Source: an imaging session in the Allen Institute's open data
# Three dendrites in visual cortex lose their glutamate signals while others keep following a film

About three minutes into this recording, a small group of dendrites in the primary visual cortex of an awake mouse stopped reporting synaptic input. They had been among the most active in view. Their brief glutamate signals all but ceased, and over the next few minutes they lost nearly three quarters of their fluorescence. Then occasional surges of glutamate began to appear on them, the largest covering a whole stretch of dendrite at once. Branches 70 µm or more away weakened, but went on receiving input about the film that the mouse was watching.

The session was a test of fluorescent indicators, and it may have caught a local injury as it happened. The cause is unproven, although the imaging light is the first suspect. The surviving branches meanwhile show excitation reaching a dendrite as variable, nearly independent streams that lie only micrometres apart.

## The system and the experiment

A cortical neuron receives thousands of excitatory synapses on its dendrites. At each one, an axon releases a puff of glutamate, which transporters, mostly on astrocytes, quickly remove. This rapid clearance helps to keep each synapse's message separate from its neighbour's.

The neurons here carried iGluSnFR4f, a membrane protein that brightens when it binds glutamate. In other work it detects the release of single vesicles in living mice (Nature Methods, 2025, PMC12904790). It reports what a dendrite is being told, and does not reveal whether the receiving cell fires. The records do not say what type of neuron was labelled, or which branches belong to the same cell. The red voltage indicator VADER was also imaged, but no voltage signal could be established from the available traces.

A fast two-photon microscope followed 238 glutamate sites, picked out by their activity, on 20 stretches of dendrite in two planes about 79 and 109 µm deep. That is near the border of layer 1 and layer 2/3. A site is a spot about a micrometre wide, and probably corresponds to one synapse or part of one.

The mouse, a four-month-old wild-type male, had no task. It saw 30 seconds of grey screen, then a five-minute film of shifting stripes ("zebra noise") twice in a row, then a minute of grey. It never ran, and only nudged its wheel nine times. Glutamate patterns recurred after 300.0 seconds, matching the film's repeat.

A "large transient" below means a rise of at least about five times a site's background fluctuation. A typical one lasted 80 ms and lifted fluorescence by about 170%. Many smaller releases go uncounted, so these rates are far below true release rates. All measurements come from this one session.

## Three branches lost their signals within about half a minute

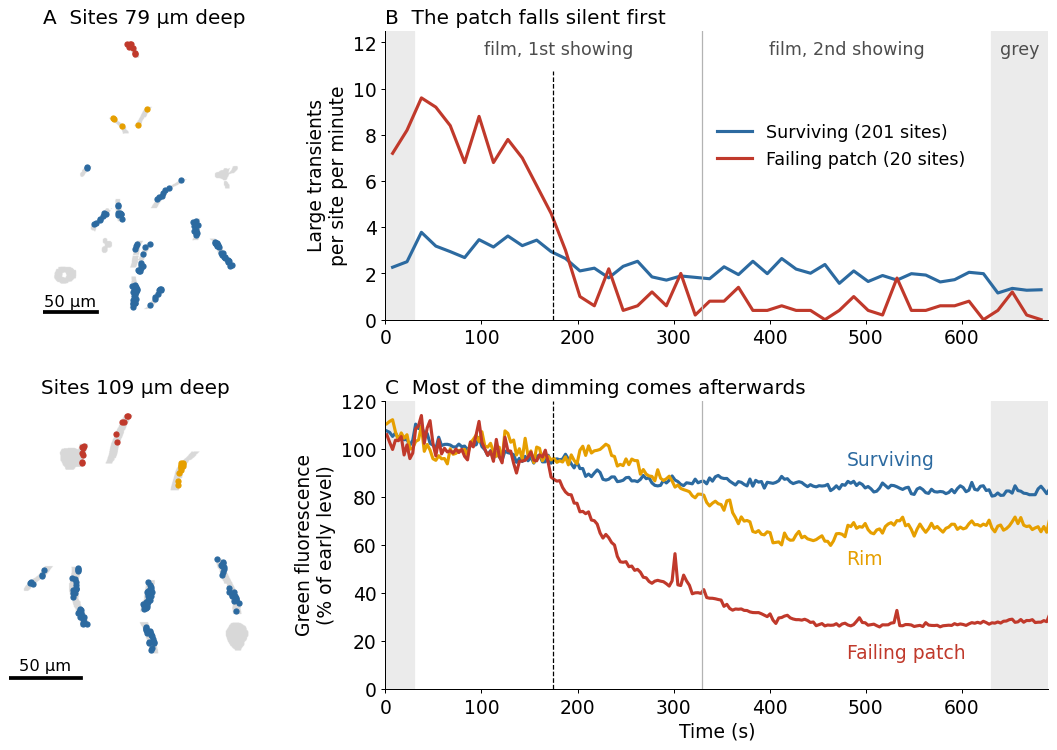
The map (A) shows the failing patch in red, a partly affected rim in orange and the surviving branches in blue. The patch held 20 sites on three branches at one edge of the field, and spanned at least 46 µm in the deeper plane.

At first these sites behaved like working visual synapses. They briefly brightened by 23% when the film began, and their activity carried a clear imprint of the film. During its first 135 seconds, each produced an average of 7.8 large transients a minute. During the same part of the second showing, they produced 0.6, a fall of 93% (B), or about 80% if somewhat smaller transients are counted. The imprint of the film was gone. None of the three branches had recovered when the recording ended, almost nine minutes after the failure.

The drop centred on 174 seconds into the recording, with an uncertainty of 169 to 194 seconds. The three branches failed at about 171, 171 and 191 seconds. They lay in two planes 30 µm apart, whose sideways alignment is unknown, but the timing suggests one disturbance extending through a volume of tissue.

Dimness alone does not account for the silence. Between 195 and 235 seconds the rate was already down to 1.1 a minute. Yet transients of the earlier relative size would still have been detected 85% of the time, against 78% before. Later dimming cut detection to 45%, which would have left about 4.5 transients a minute, far more than were seen. Nor were these just busy sites returning to average. The initially busiest sites on surviving branches went from 6.4 to 4.2 a minute over an interval in which their counterparts in the patch went from 7.8 to 0.4.

The wheel did not move during the failure, and the tracked focus shifted by less than a micrometre. The tissue may nevertheless have warped. Between about 195 and 230 seconds, a structure the size of a cell body in the patch brightened by about 20% in both colours, while another 170 µm away dimmed by about a quarter.

Local axon terminals may have stopped releasing glutamate, as would happen if they became depolarized or ran short of energy. But the failure could as well lie on the receiving side, in a damaged sensor or a dendrite swollen or pushed out of the scanned strip. In hippocampal slices, receiving cells were more vulnerable to brief energy failure than axons were (Passlick and colleagues, eLife, 2024).

## Dimming ran more slowly than the silence and reached a rim 50 µm away

The patch began to dim as its transients dropped, but at 174 seconds it still had 89% of its early brightness. It reached the midpoint of its decline about 55 seconds later, and settled at 27% (C). Three branches about 50 to 60 µm away dimmed less and generally later. They reached their midpoints between 267 and 336 seconds, compared with 211 to 269 seconds in the patch, and settled at 68%. Their pooled transient rate fell from 3.3 to 1.2 a minute.

The 14 more distant branches kept 83% of their brightness, but they were not untouched. Their rate fell by a third, from 3.3 to 2.2 a minute, and three of them lost about 60%, as much as the rim. The fall came mostly within a minute of the failure. That timing suggests a wider disturbance of the tissue or of its focus, although bleaching and habituation to the film may contribute.

A simple shadow over the patch should have dimmed both colours alike. Green fluorescence there fell by 73%. Red fell by only 23% overall, though by about half at most of the deeper sites. At one spot, red fluorescence rose fivefold two to three minutes after the failure, and then faded. New fluorescence is a known sign of laser damage in mouse brain (Galli and colleagues, PLoS One, 2014), but a passing rise fits a bright particle drifting through the spot at least as well.

My guess is a focal injury from light or heat. Swelling, acidification or destruction of the sensor could each then dim the membranes. A blocked capillary is another candidate. A full spreading depolarization, the wave that underlies migraine aura, fits poorly. Such a wave should have flooded the whole field with glutamate within seconds, and no such flood occurred.

## The silent patch produced surges of glutamate

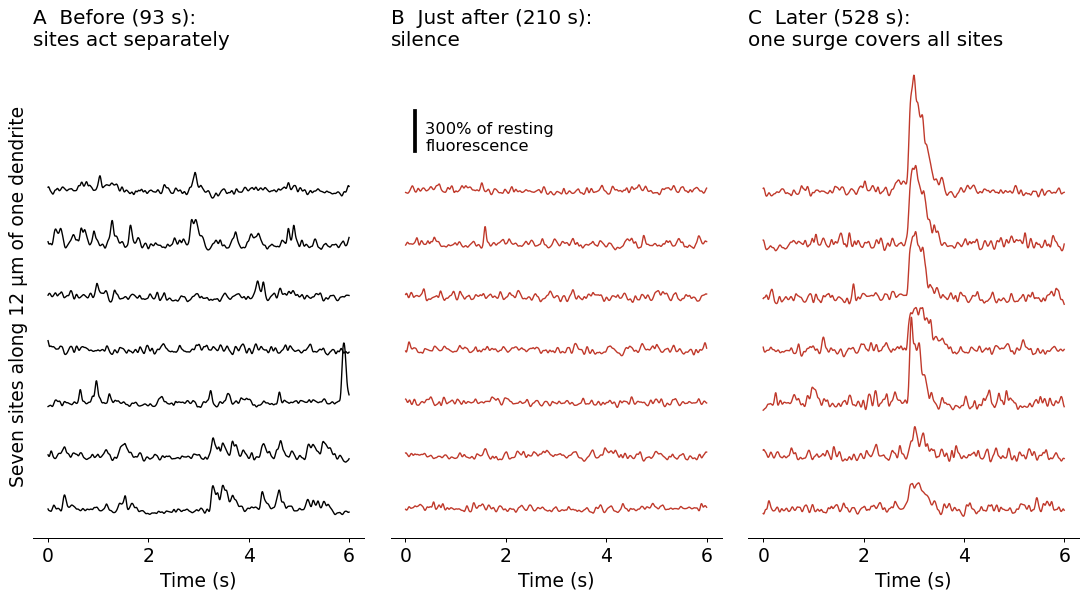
The figure follows the same seven sites through three stages. At first they receive largely separate inputs (A). Then they are nearly flat (B). Five minutes later, all seven rise together along 12 µm of dendrite (C). In this, the largest surge, their combined fluorescence rose by about 440% and stayed above half its peak for 335 ms.

A surge here means that the combined fluorescence of six or more adjacent sites at least doubled, averaged over 200 ms. The patch produced none before the failure and ten afterwards, on two of its three branches. The first came about 95 seconds after the silence began. The median surge lasted about 220 ms. The longest, about a second, came almost entirely from one site. After the failure, each group in the patch produced 0.38 surges a minute, against 0.03 for groups elsewhere. Twice, the cell-sized structure in the patch lit up as well. Its 160 µm² brightened by about 150% and 180%, whereas before the failure it had never risen by more than 35%.

The surges did not recur at the same moment of the film, and two came after the film had ended. Two of the ten, including the largest, came about two seconds after a wheel movement, while the brain was still moving. The rest had no such link. The surviving branches did not join in, as they would have for a jolt of the brain or a flash of stray light.

These events resemble the glutamate "plumes" described in awake mice by Parker and colleagues (Neuron, 2021, as summarized in PMC12613364). Plumes are regarded as a marker of inefficient glutamate clearance, and they become more frequent just before a spreading depolarization ignites. The surges here may likewise be uncontrolled release into tissue that no longer clears it well. They also show that some of the sensor still worked in the silent patch.

The match is incomplete. Only four of the ten surges clearly involved five or more of the seven sites on their branch. The dim background also inflates their percentage size, and in absolute brightness most were smaller than the largest earlier events in the patch. Failed clearance is itself a guess, since glutamate uptake proved resilient in the slice study above.

## At least half of the surviving sites followed the film, unreliably

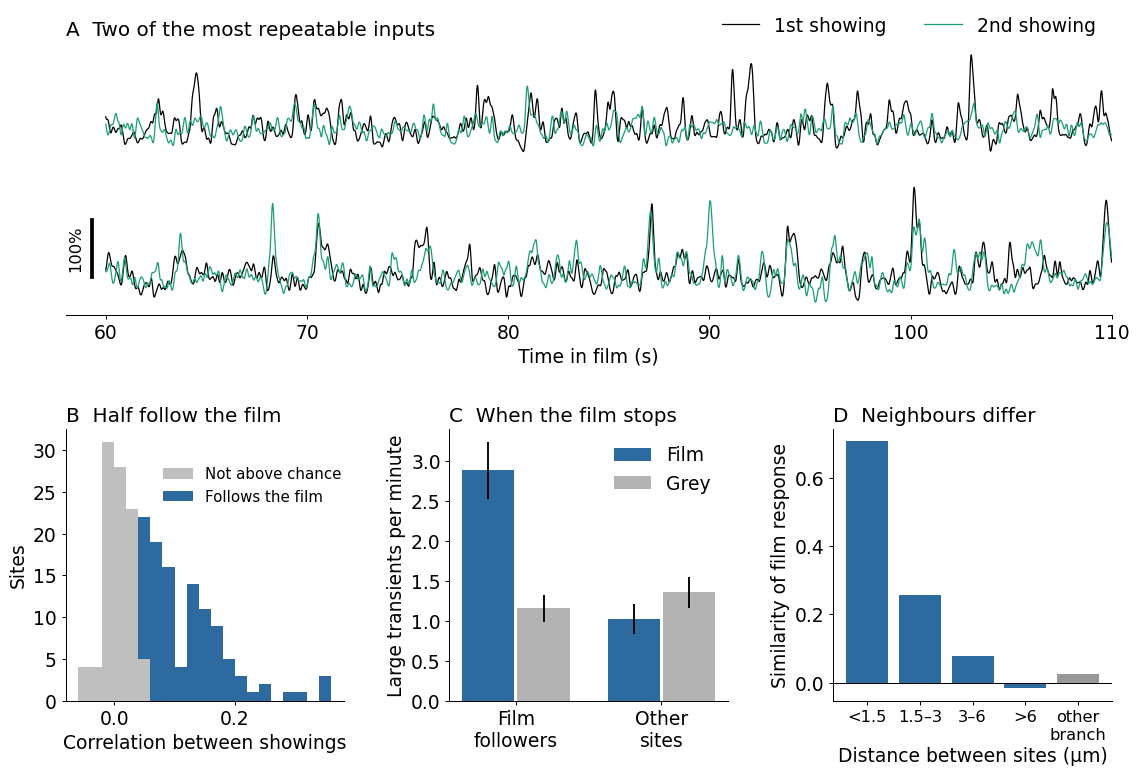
On the surviving branches, 106 of 201 sites (53%) repeated their pattern across the two showings, where chance would give about two (A, B). Every branch had at least one such site. The count was the same after allowing for brain motion, and 107 after removing the signal common to the whole field. Only three sites repeated in the red channel, which argues against light leaking from the screen. Among sites at least 3 µm apart, which are unlikely to be one synapse counted twice, the share was 47 of 80.

Many of these inputs kept their character while the patch failed nearby. Of 89 sites that followed the early part of the film, first shown before the failure, 53 also followed the later part, both showings of which came afterwards.

Single responses were far from dependable. Among film-following sites, the median correlation between showings was 0.11, and the best was 0.35. Only 11% of their large transients recurred within 100 ms of the same moment in the other showing, against 2% by chance. The repeatable part of the response was spread over about 250 ms. Much of the apparent unreliability is photon noise. With that set aside, roughly 40% of a typical follower's slower fluctuation repeated. Variable spiking and probabilistic release probably account for much of the rest.

When the film gave way to grey, the 89 early followers dropped from 2.9 to 1.2 large transients a minute (C). Their rate had roughly doubled at the opening switch from grey to film. The other 112 sites went from 1.0 to 1.4, no more than they varied from minute to minute during the film. Mean fluorescence, which includes the sensor's resting glow, fell by only 2% when the film ended. The film thus added strong input at some sites, and left the others about as active as they were with a grey screen.

## Neighbours carried different messages, but one distant pair shared one

Film-following sites less than 1.5 µm apart had similar responses, with a similarity of 0.71 on a scale where 1 means identical once noise is allowed for (panel D above). At that spacing they are probably often the same synapse, or share its spilled glutamate. Similarity fell to 0.26 at 1.5 to 3 µm and to 0.08 at 3 to 6 µm. Beyond that it was about zero, as it was between different branches (0.03).

Among well-separated sites, sharing a branch gave no reliable advantage. A stretch of dendrite thus sampled many different features of the film, probably from many different axons. Other work describes local clustering of inputs with overlapping receptive fields in mouse visual cortex (discussed in PMC8239006). Any clustering of film responses here was weak, or confined to distances at which optical blur could imitate it.

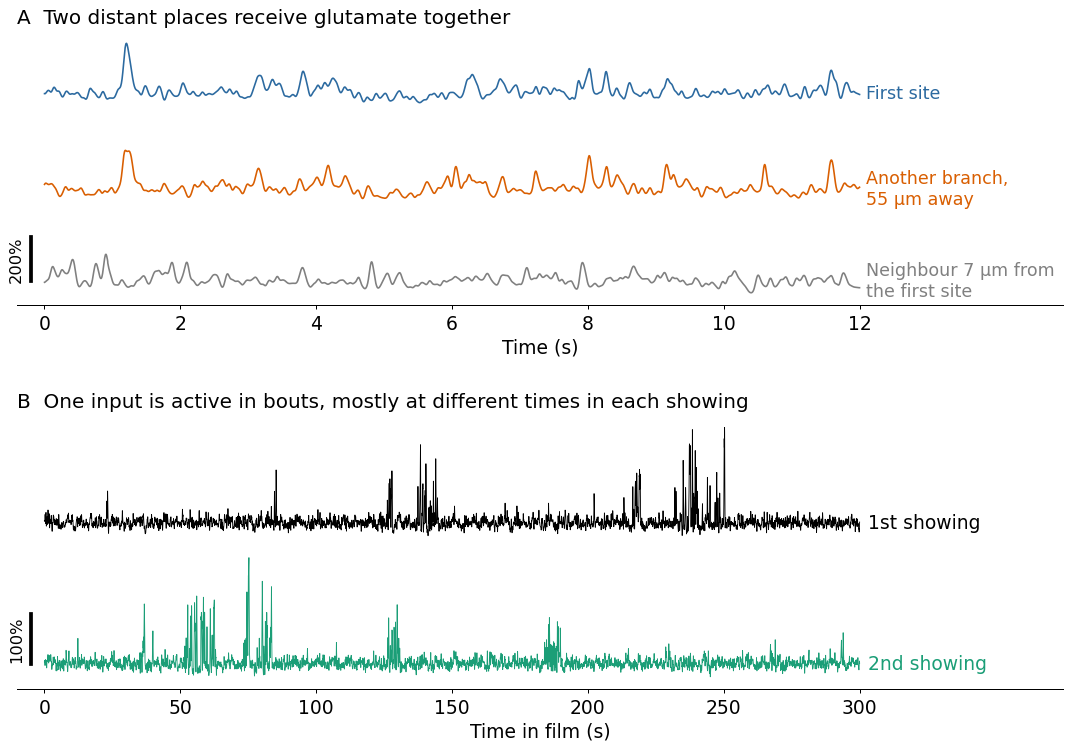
Distant sites also fluctuated almost independently from moment to moment. Across about 19,500 distant pairs, the correlation not explained by the film averaged below 0.01, or about 0.06 with photon noise set aside. One link stood out, between two places on different branches 55 µm apart (A). Of 66 large transients at the first, 51 (77%) were accompanied within 20 ms by a clear rise at the second. Chance would give 5%.

The two rose together with a lag of 5 ms or less. The link held in both showings, more weakly after the film ended, and while the mouse was still. It was about three times stronger within a showing than across showings, so a shared taste in stimuli cannot explain it. A neighbour 7 µm from the first site did not take part. The simplest explanation is one axon contacting both branches, although no axon was traced. If so, a common source bound these two inputs far more tightly than proximity bound ordinary neighbours.

## One input switched on for seconds at a time

Three sites within 2 µm of each other, probably a single input, followed a schedule of their own (panel B above). They packed 109 of their 135 large transients into ten bouts, each lasting 1.5 to 11 seconds. The bouts filled only 8% of the recording. The input produced about two large transients a second within them, and one every 25 seconds outside them.

The film did not set this schedule. Bouts in the two showings overlapped for 1.4 seconds, against 2.3 expected by chance. None began within six seconds of a wheel movement, and other branches were no more active during them. The patch lay more than 200 µm away, but the first bout came only about 18 seconds before its failure, so a connection cannot be excluded.

The parent neuron may switch between quiet and active states, or it may report something that was not measured, such as eye position or whisking. The grey periods were too short to tell whether the bouts needed the film.

## Recent history and movement left small marks

The film's opening drew a larger response the first time. Coming after grey, it raised fluorescence on the surviving branches by 12%, about the largest half-second rise of the session. Coming straight after the first showing, the same frames raised it by 3%. Adaptation to contrast would produce this difference. However, each case occurred only once, and the failure came between them. Red fluorescence also rose by 9% the first time, so part of that rise may not be glutamate.

A large transient left no visible depression behind it. From 150 to 500 ms afterwards, film-following sites were 9% above their mean, compared with 4% at the same moment of the other showing. The excess was gone after a second. A similar excess preceded the transient (6% against 2%). This points to brief spells of raised firing in the sending neuron, which could hide any depression at the synapse itself.

In the second before the mouse nudged the wheel, green fluorescence on the surviving branches was 1 to 2% above its usual level, and it stayed raised for about three seconds after. This could be arousal recruiting excitatory input ahead of action. But the brain had already begun to move in that second, and red fluorescence rose by up to 1% as well. These nine nudges therefore do not establish a signal that anticipates movement.

